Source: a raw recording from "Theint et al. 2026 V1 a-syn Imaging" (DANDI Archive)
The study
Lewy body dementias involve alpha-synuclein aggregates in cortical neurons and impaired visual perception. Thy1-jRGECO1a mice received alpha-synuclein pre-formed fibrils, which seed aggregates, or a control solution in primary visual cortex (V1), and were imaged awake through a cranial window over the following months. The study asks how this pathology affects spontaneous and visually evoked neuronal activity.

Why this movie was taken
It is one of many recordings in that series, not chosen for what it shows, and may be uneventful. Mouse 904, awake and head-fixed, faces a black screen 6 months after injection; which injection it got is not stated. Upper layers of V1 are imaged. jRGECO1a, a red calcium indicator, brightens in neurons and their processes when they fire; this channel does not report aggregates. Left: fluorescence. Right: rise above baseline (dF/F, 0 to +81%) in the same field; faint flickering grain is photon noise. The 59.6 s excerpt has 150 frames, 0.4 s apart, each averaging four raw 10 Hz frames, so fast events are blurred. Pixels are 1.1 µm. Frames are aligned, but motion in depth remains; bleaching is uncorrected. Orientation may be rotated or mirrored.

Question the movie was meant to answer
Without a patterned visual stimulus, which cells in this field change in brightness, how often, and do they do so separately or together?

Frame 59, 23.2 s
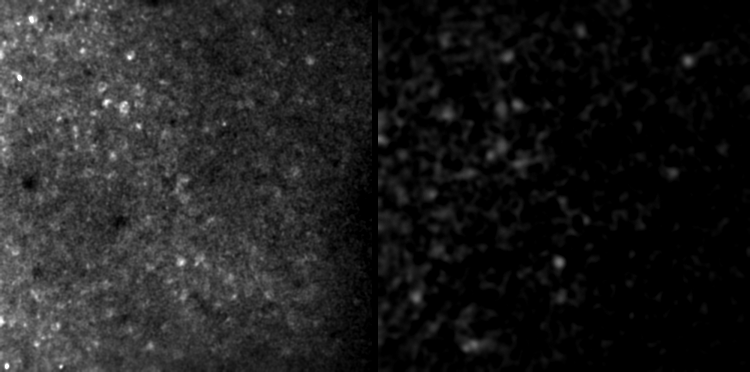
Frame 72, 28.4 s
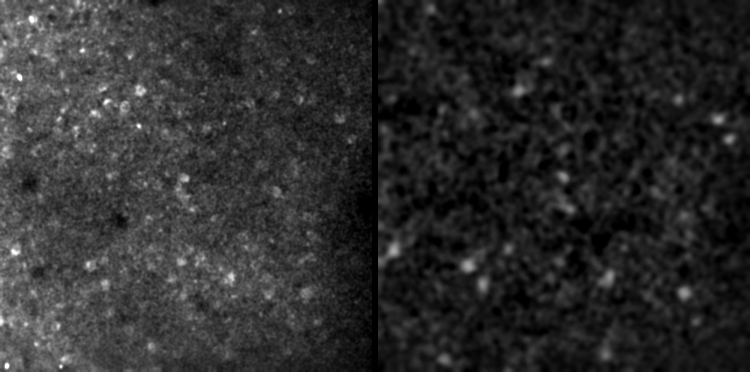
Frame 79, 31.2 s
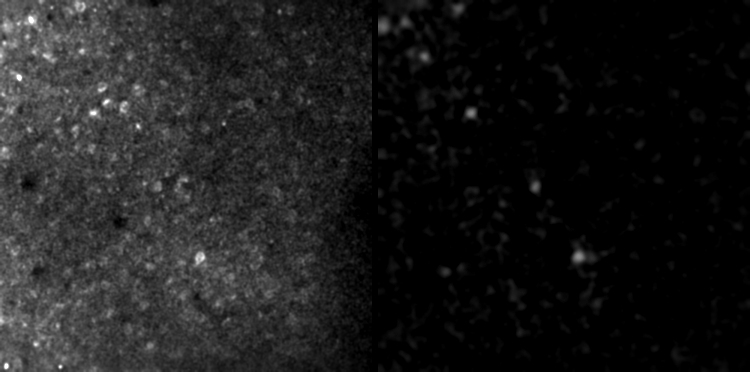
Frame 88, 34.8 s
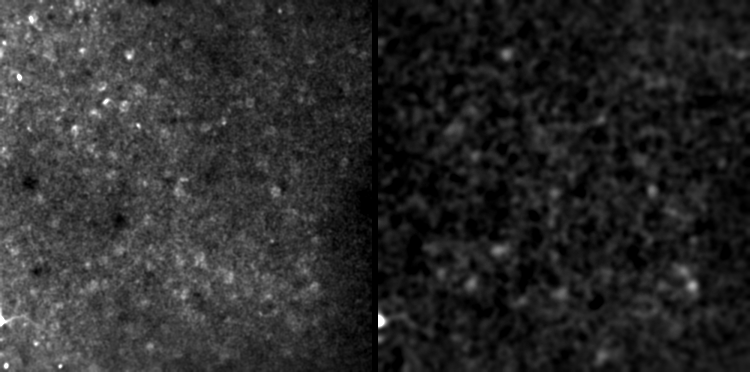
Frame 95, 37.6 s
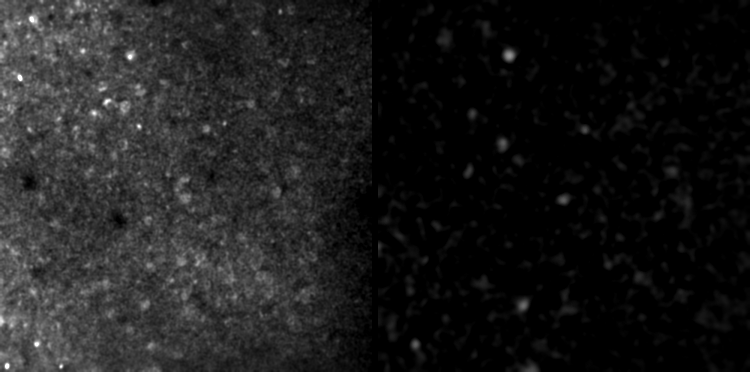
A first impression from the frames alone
Diffuse activity may cross the patch, in opposite directions in different episodes. Around 22.0 s the diffuse signal looks stronger toward the right and lower right; at 23.2-23.6 s the right half is dark while the left is still raised. Around 45.2 s the rise starts on the left, and by 46.8 s the last remnant is at the lower right, as at 39.2 s. The order therefore reverses, which a fixed illumination gradient would not do. Inference: slow waves of input or arousal-linked drive crossing V1 in varying directions, or two subregions with separate input. Brain tilt in depth could mimic this, and the near-vertical boundary at 23.2 s is a reason for caution.

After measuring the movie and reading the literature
Background activity is uneven, not shown to travel
The faint background glow of mouse visual cortex really does brighten more on one side of a 0.4 mm field at some moments and on the other side at others, often together with nearby cells, but the order in time is no more wave-like than randomly shifted side-to-side differences would give.

Three tests that would settle this could not be run: timing in the raw 10 Hz frames, a depth reference, and behaviour. What follows is limited to 0.4 s averages.

The first reader saw the diffuse glow of V1 favour the right, then the left, and in another episode the reverse. At 5 of 5 named moments the measured tilt has the described sign: right and lower right at 22.0 s, left at 23.2-23.6 s, left and top at 45.2 s, mainly bottom at 46.8 s, right at 39.2 s. Most are 3-4% from centre to edge against a split-half error below 0.1%. The vertical edge at 23.2 s is a smooth slope, probably cut off by the display's zero. All five other movies show such tilts.

The tilts look partly neuronal. Brief brightenings of cells are commoner on the side where the background is raised: significant on 8 of 12 movie-axes, in 5 of 6 movies, but weakly (main r 0.28 on both axes), and after excluding pixels around bright cells. An earlier version failed its control, because contrast grows with brightness; with scaling removed, negative peaks show no relation. Fourteen static specks do not brighten with the background, as gain change would require. Against this, motion measures predict 27% of the main movie's left-right tilt, although at most 5% of every other tilt measured, so depth motion may contribute. Fine-pattern contrast also follows brightness (r 0.90), which alone would fit a gain change.

Travel is another matter. A front should tilt the field one way as an episode begins and the other way as it ends. That holds in 12 of 25 episodes, against 9.6 for tilts shifted in time (p 0.18), and in none of the other five movies beyond chance, the closest being 13 of 21 in the same mouse (p 0.07). Median delay is 0.17 s, as in shuffles. For the three named episodes p is 0.06, 0.43 and 0.25. One statistic, planar fit quality, exceeds shuffles in the main movie (p 0.014, uncorrected) and in no other. Synthetic waves of 0.4-0.8 s in every episode would have shifted the statistics; waves of 0.1-0.2 s barely would. Fast or occasional waves remain open.

The best account is a largely synchronous fluctuation (81% of tile variance) plus weaker population activity favouring different places at different times. Two such fluctuations in sequence can look like a passing front. Why places differ is untested.

Coherent V1 neuropil whose correlation falls gently with distance, more heterogeneous in quiet wakefulness, is published (PMC5519560); only range, indicator and black screen differ. The source paper could not be opened. The injection group is unknown, and nothing here bears on alpha-synuclein.

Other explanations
1. Slow waves crossing in varying directions (about 10%). For: the order of sides in the two named episodes; 22.4 s p 0.06; main planar R2 p 0.014; other6 reversal p 0.07. Against: no excess delay or reversal at 0.05 in 6 of 6 movies. Synthetic waves in every episode taking 0.4 or 0.8 s gave dot statistic -0.13+-0.15 and -0.36+-0.09 and delay 0.27+-0.04 and 0.40+-0.04 s, against 0.09 and 0.17 s observed. Crossing times of 0.1-0.2 s were barely separable (delay 0.19+-0.02, 0.21+-0.03 s), and waves in only a minority of episodes were not simulated, so neither is excluded.
2. Brain tilt or depth motion (about 12% as main cause). For: 27% of main gx is predicted by motion/template measures; 52% of the common mode in other5. Against: gy 5% in main and at most 4% for either gradient in the other five movies, which still show gradients; coupling to transients survives removal. These measures are weak proxies for depth; no z-stack, so not excluded as contributor.
3. Laser/PMT gain or illumination (about 2%). For: fine-pattern contrast follows brightness, r 0.90; one other movie (other2) has puncta slope 0.40+-0.20. Against: puncta slope about 0, not 1, in main and near 0 in three others; other5 had none usable. Dark spots are mostly less modulated than surroundings (one exception, two partly clipped).
4. Light spread from active somata (under 5%): excluding 11 px around bright cells leaves gradient SD at 1.8% and 1.67%.
5. Processing: clipping at 0% dF/F probably makes the sharp edge. The gradient was measured in the fluorescence panel, so the right panel's processing did not make it. Rigid shifts of at most 1 px cannot give 7% side differences across a smooth field (inference). Averaging four frames blurs fast events and could hide or smear a wave.

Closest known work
PMC5519560 (Front Neural Circuits 2017; passages opened) is the nearest. Same: two-photon L2/3 neuropil in mouse V1 is highly coherent across the field, correlation declines gently with distance (about 11% at 200 µm), structure is more heterogeneous in quiet wakefulness. Differs: OGB/GCaMP6s, correlations during gratings, fields of 200-250 µm, no moment-to-moment gradient directions. Left as new: only a larger distance (0.93 to 0.60 over about 400 µm), another indicator and a black screen; an extension, not a new phenomenon.
PMC8632658 (passages opened): states that spontaneous activity generates propagating waves in cortex and that calcium imaging does not map them easily; barrel cortex, averaged responses.
PMC6510533, PMC5550430, PMC8385384 (abstracts only): widefield fluctuations, V1 seizures as standing then spreading waves, flow analysis.
PMC6181368 (abstract only): Thy1-jRGECO1a mice.

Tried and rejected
- The first event-gradient test failed its control: negative peaks correlated just as well (0.49, 0.30), because local contrast scales with brightness. Rebuilt with contrast scaling and tile-frame noise removed; the weaker relation left was repeated with masking and motion removal. The lag result of a check used the failed event list and is withdrawn.
- Motion regression including pattern contrast gave R2 0.88 for the common mode and about 0.61 for gradients; contrast is itself brightness-dependent, so it was dropped. This is a judgement, supported by the puncta.
- Single-punctum slopes were too noisy and the two brightest puncta are saturated; pooled instead.
- Dark-vessel test weakened by clipping (11-13% of samples at two spots).
- Not possible here: raw 10 Hz timing, depth reference, behaviour, grating onset times.

